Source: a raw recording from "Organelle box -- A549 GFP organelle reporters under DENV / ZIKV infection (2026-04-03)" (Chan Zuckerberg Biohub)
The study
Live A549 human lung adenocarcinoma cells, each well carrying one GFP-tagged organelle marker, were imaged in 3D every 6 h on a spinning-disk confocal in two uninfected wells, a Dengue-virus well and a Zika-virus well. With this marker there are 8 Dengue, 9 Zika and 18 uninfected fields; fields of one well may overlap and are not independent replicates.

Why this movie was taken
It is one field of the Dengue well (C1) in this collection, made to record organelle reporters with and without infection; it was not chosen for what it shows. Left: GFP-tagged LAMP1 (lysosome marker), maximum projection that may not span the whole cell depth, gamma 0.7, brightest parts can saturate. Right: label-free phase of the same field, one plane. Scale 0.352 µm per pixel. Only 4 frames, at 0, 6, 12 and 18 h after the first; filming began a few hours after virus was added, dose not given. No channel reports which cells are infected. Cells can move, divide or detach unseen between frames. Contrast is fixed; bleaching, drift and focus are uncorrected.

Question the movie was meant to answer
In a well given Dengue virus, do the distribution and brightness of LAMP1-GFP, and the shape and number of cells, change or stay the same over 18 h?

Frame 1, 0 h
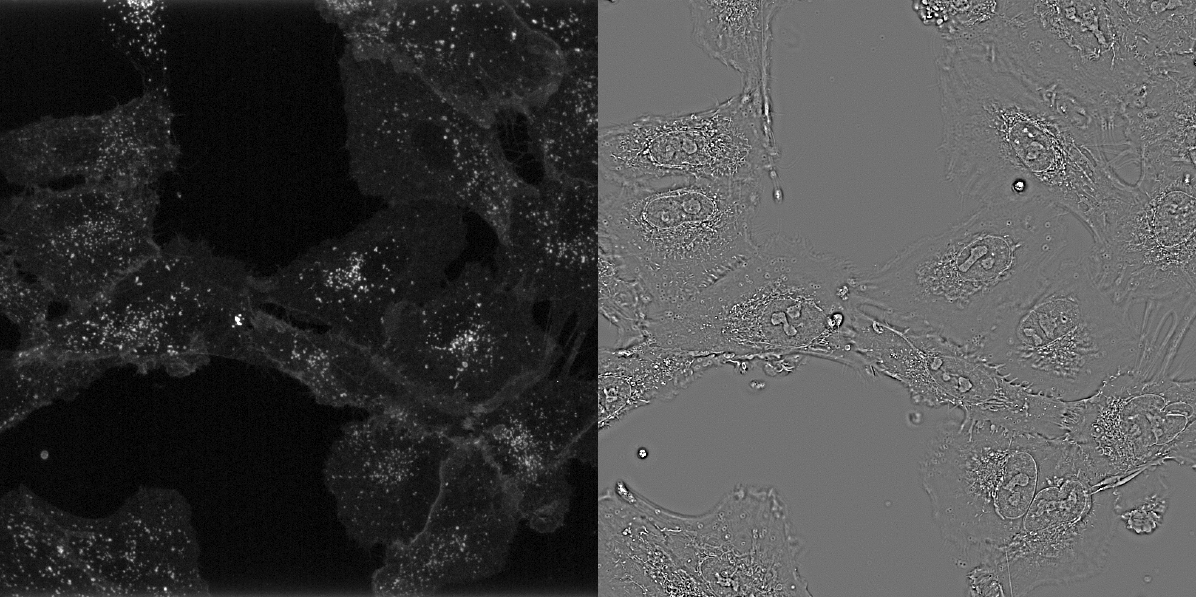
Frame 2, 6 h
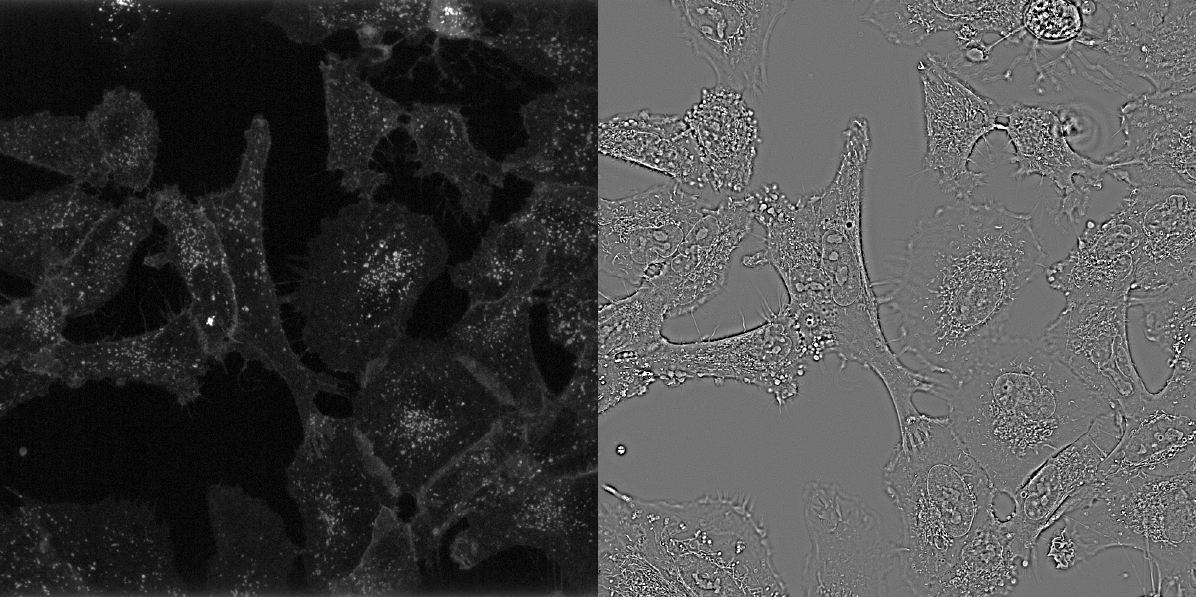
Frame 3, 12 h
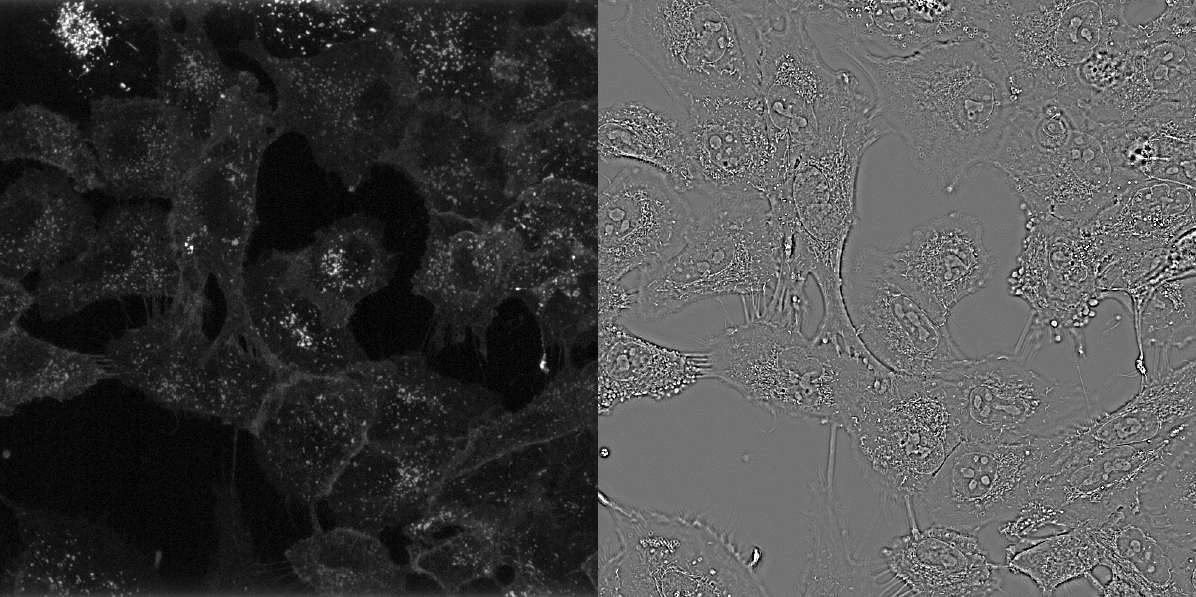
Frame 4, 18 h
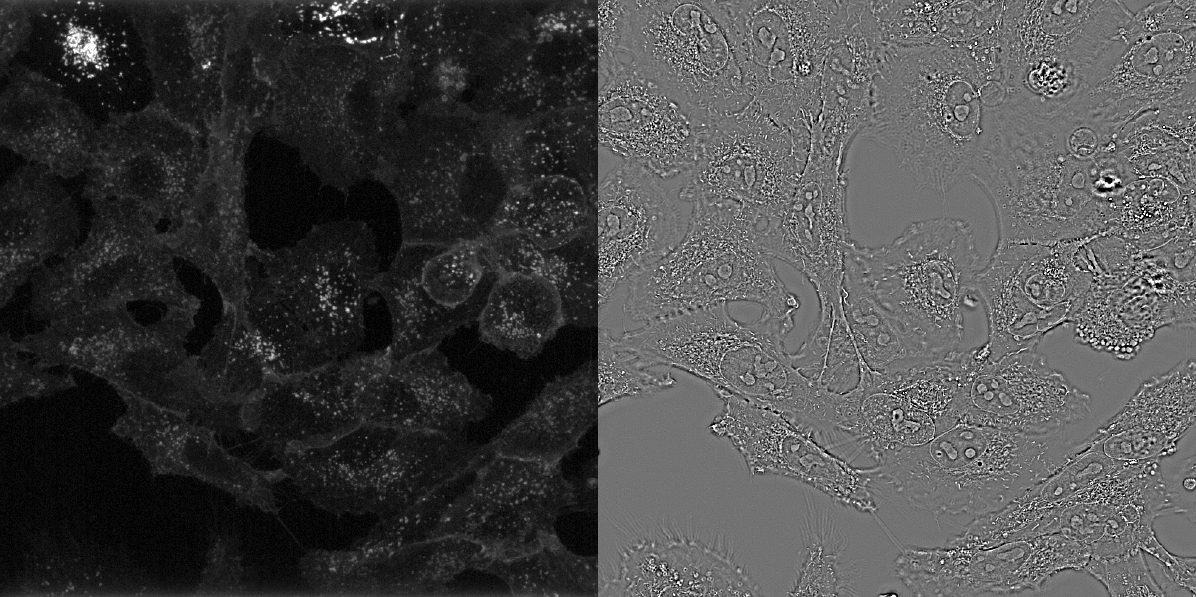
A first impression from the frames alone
Possible cell-in-cell structure: a round LAMP1-rimmed cell with its own nucleus and lysosomes beside a flattened second nucleus. The frames show a faint rounded LAMP1 outline at 12 h that is sharp at 18 h. It encloses lysosomes and an intact nucleus, and a second, flattened nucleus lies against it. In entosis the outer nucleus is typically pushed into a crescent. An inner live cell that kept its own lysosomes would be at an early stage, before digestion. Inference: the LAMP1 rim could be the inner cell's plasma membrane, the host's vacuole membrane acquiring LAMP1, or both. Stacking of one cell over another fits the projection equally well. A link to Dengue is not shown.

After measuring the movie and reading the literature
One lung cell possibly nested inside another
In one frame of one field from a Dengue-virus well, a small round cell with its own nucleus and lysosomes lies against a neighbour's crescent-shaped nucleus and looks like a cell inside a cell, but the flattened images cannot show whether it is enclosed and nothing ties it to the virus.

Whether one cell is truly inside the other cannot be tested here. That needs sections through the depth, two-coloured cells and frequent imaging; these files hold one maximum projection and one phase plane every 6 h. Projection of an overlapping cell could by itself produce a ring within another cell's outline.

What is seen is one event in one frame, in 1 of 6 movies. At 18 h a round LAMP1-GFP outline about 18 µm wide stands out over most of its circumference. It scored highest of 24 frames for closed contours, only narrowly (0.24-0.25 against 0.23 for an ordinary cell), and a simpler smoothness test did not set it apart from random positions. Phase shows a nucleus with nucleoli and granules inside it, and a second nucleus below with a concave edge along the rim, in a flat cell with its own lysosomes. Thin GFP-positive material lies outside about two thirds of the ring; at the upper right the rim merges with a bright junction. At 12 h only arcs are visible, scoring like ordinary texture, without a crescent nucleus, so the claimed two-frame history is weak.

The rim itself is unremarkable. LAMP1-GFP outlines cell edges throughout, and this rim (34.5) matches the tall neighbour (29.7) and rims in uninfected wells (23.7, 33.1). Nothing indicates a host vacuole that has acquired LAMP1.

The crescent nucleus, and the visual sharpness of both nuclei in one phase plane, lean towards an indented or invaded host. The texture measure did not back the sharpness argument, and a neighbour pressing sideways could dent a nucleus. Rimmed overlaps occurred in 5 of 5 other movies, both uninfected fields included. In the Zika well a brighter full ring at 6 h lies between overlaps at 0 and 12 h: cells shifting, or entry and release. I give cell-in-cell or deep invagination about 52%, full enclosure about 30%, and overlap about 43%.

Dengue cannot be implicated: one event, no infection marker, a similar ring with Zika, and two control fields.

The record has no paper and mentions none of this. The nearest opened paper, PMC5624876, shows the same figure in 1.5-2% of adherent A431 and MCF7 cells with enclosure proven by electron microscopy, and also rounded cells lying in craters of spread cells uncovered; liver cancer cells do it at 1-3%. No flavivirus link was found. What is left as new is at most one possible A549 example of a known phenomenon. The archive's z-stacks could settle closure.

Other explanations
1) A rounded or taller cell overlapping, or wedged beside or under, a flat neighbour, about 43%. For: LAMP1-GFP outlines steep cell edges here; rimmed overlaps occur in infected and uninfected fields; in ZIKV_4 a brighter ring (63.5) is an off-edge overlap at 0 h, complete at 6 h, a flattened overlap at 12 h, so a full ring can arise as cells shift (identity across 6 h is inferred; entry and release would look alike). Against: crescent nucleus and same-plane sharpness, neither decisive; pressure from an adjacent cell can also dent a nucleus.
2) Host vacuole membrane acquiring LAMP1 as source of the rim: about 6%, counted within the cell-in-cell 52%. Against: rim no brighter than ordinary edges.
3) One binucleate or recently divided cell with a folded nucleus, about 4%. Against: separate lysosome clusters and a LAMP1 rim between the nuclei.
4) Noise, saturation or display artefact making the ring itself, about 1%. Against: GFP rim and phase contour coincide.
5) A Dengue effect: cannot be assigned; n=1, no infection marker, similar ring in the Zika well, rimmed overlaps in controls.

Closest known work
Nearest: PMC5624876 (opened, passages read): entosis in adherent A431 and MCF7 cells at 1.5-2%; stage 1 has a round inner cell, round nucleus with nucleoli, crescent host nucleus; complete cover shown by correlative SEM; it also shows, under drug treatment, a rounded cell sitting in a crater of a spread cell without being covered, which is the rival here; LAMP1 in the vacuole is cited. Same: shape, adherent culture. Differs: cell line, enclosure proven, no virus. Left as new: only a possible example in an A549 LAMP1-GFP culture given Dengue virus.
PMC10787830 (opened): entosis in 1-3% of adherent liver cancer cells, crescent nucleus; LAMP1 up-regulated after Rnd3 loss, vacuole LAMP1 recruitment cited.
PMC7563411 (opened): review; inner cell can live, divide or escape. No A549 or virus passage returned.
PMC9102690 and PMC4648412: opened with search words, no match for A549 (nor, in the former, virus or LAMP1).
PMC7822940 (not opened; abstract): live inner cells sit in vacuoles of stable pH before acidification.
Searches for cell-in-cell with Dengue/Zika or other viruses gave no relevant paper; a limited index, not proof of absence.

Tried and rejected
Radial ridge score against 1000 random centres: did not discriminate. Closed-contour detector over 24 frames: ranks the target first by a small margin, also flags ordinary cells, and gives the visible ZIKV_4 ring only 0.15-0.17, so not used to compare conditions. Phase texture as a focus measure: uninformative; inner nucleus 44.5, host nucleus 39.3, tall neighbour 48.4, ordinary nucleus 26.0, so both nuclei of the pair were nearer the tall cell than the ordinary one, which does not support my same-plane argument. Brightness as a test of vacuolar LAMP1: rim ordinary. Inside/outside brightness as a test of stacking: rejected, since a maximum projection does not add layers.

